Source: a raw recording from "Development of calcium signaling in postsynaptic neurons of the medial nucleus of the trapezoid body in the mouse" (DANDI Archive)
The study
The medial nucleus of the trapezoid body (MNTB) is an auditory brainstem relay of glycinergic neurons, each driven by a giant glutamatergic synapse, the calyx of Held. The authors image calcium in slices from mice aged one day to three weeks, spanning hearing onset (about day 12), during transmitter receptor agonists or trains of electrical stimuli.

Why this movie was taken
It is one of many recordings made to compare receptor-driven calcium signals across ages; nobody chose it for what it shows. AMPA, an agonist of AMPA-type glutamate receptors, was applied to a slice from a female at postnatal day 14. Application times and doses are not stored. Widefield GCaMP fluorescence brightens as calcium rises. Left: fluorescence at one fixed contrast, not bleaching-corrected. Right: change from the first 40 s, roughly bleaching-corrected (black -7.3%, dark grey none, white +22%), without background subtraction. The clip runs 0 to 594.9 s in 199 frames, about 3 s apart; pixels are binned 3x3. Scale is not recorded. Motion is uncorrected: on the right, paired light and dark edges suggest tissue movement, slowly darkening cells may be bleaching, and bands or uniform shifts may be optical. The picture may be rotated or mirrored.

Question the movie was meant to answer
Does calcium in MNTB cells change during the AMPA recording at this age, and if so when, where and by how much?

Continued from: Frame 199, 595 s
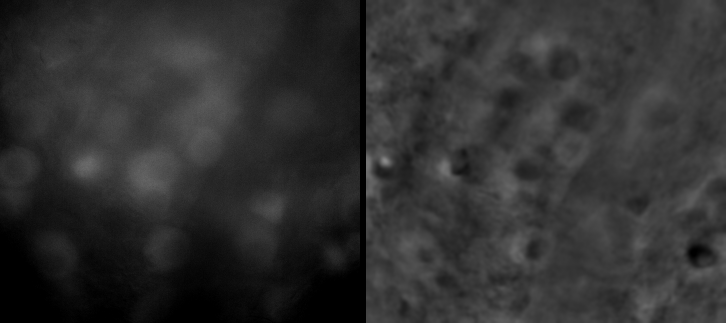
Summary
MNTB principal neurons are inhibitory relay cells, each normally driven by one calyx of Held. Bath AMPA bypasses the calyx and acts on glutamate receptors directly. Calcium can then enter through calcium-permeable receptors or, after depolarization, voltage-gated channels, while buffering, pumps, exchangers and mitochondria oppose the rise.

The cells were quiet through the baseline. Two isolated rises were clear by 96-108 s; one mostly faded by 126-138 s and the other, in a deeper soma, kept climbing to about 145 s. From about 141-162 s many somata brightened nearly together, the isolated bright soma among the first, and by 180 s many read 12-14% above baseline over a background of about 8%. The strongest soma, which started late, peaked near 21% at 210-231 s, held to about 243 s, then declined; others had begun recovering from about 200-210 s. From 330 s recovery continued at a slowing rate, with no second response before 595 s. Receptor desensitization, AMPA washout and calcium clearance could all have shaped this decline. Late rims and dark centres mostly fit drift, defocus or bleaching, perhaps with swelling.

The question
Partly answered. Calcium very probably rises in many MNTB somata: the map is flat at 0 s, clear cell-shaped increases stand out at 180 s, and much of their excess has gone by 358 s. Onset clusters at 141-162 s, with the strongest peak near 210-231 s. The response is uneven: the isolated soma gives only a brief early rise, the crisp one a modest rise, and the triangular one none above its surroundings.

Amplitude is less secure. The 21% peak includes about 12-13% background, which may be neuropil, out-of-focus cells or optical change, while haze dilutes each cell's own signal. Before onset the field had sagged 2-3% below baseline, so the rise from that level is a few points larger. Another P14 AMPA recording, from a different animal, also starts to rise near 150 s, which supports a bath-applied agonist, but the link stays unproven without application times. The bleaching correction returns the field to baseline at the end by design, so 475 and 595 s cannot establish full recovery to rest.

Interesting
1. Somata that are bright at rest respond unlike their dimmer neighbours. The isolated soma jumps by about 3 points at 138-147 s and its contrast is back to its earlier level by about 225 s; the crisp one gains about 30% over its surroundings by 180 s; the triangular one shows no cell-shaped rise. They could be closer to GCaMP saturation, clear calcium faster, be damaged or lack effective AMPA drive. Confidence: moderate to high for the pattern, low for the cause. Test with a viability dye, ratiometric calcium imaging and a depolarizing potassium challenge.

2. Several somata look broader and rounder after the rise: the late-starting one widens by about a quarter to a third between 180 and 358 s, while the crisp one barely changes. This could mean swelling from ion and water entry. Confidence: low, because the tissue drifts and defocus at different depths could do the same. Test with z-stacks and a calcium-insensitive cell fill, with and without an AMPA receptor blocker.

3. Onset and recovery differ between neighbours: the late-starting soma became the strongest responder and stayed high as the central pair lost contrast, while the isolated soma started early and faded first. This could reflect receptor composition, potassium conductance, clearance or drug access. Confidence: moderate for the timing, low for the cause. Test with repeated timed local puffs, patch recordings, and blockers of calcium-permeable AMPA receptors and voltage-gated calcium channels.

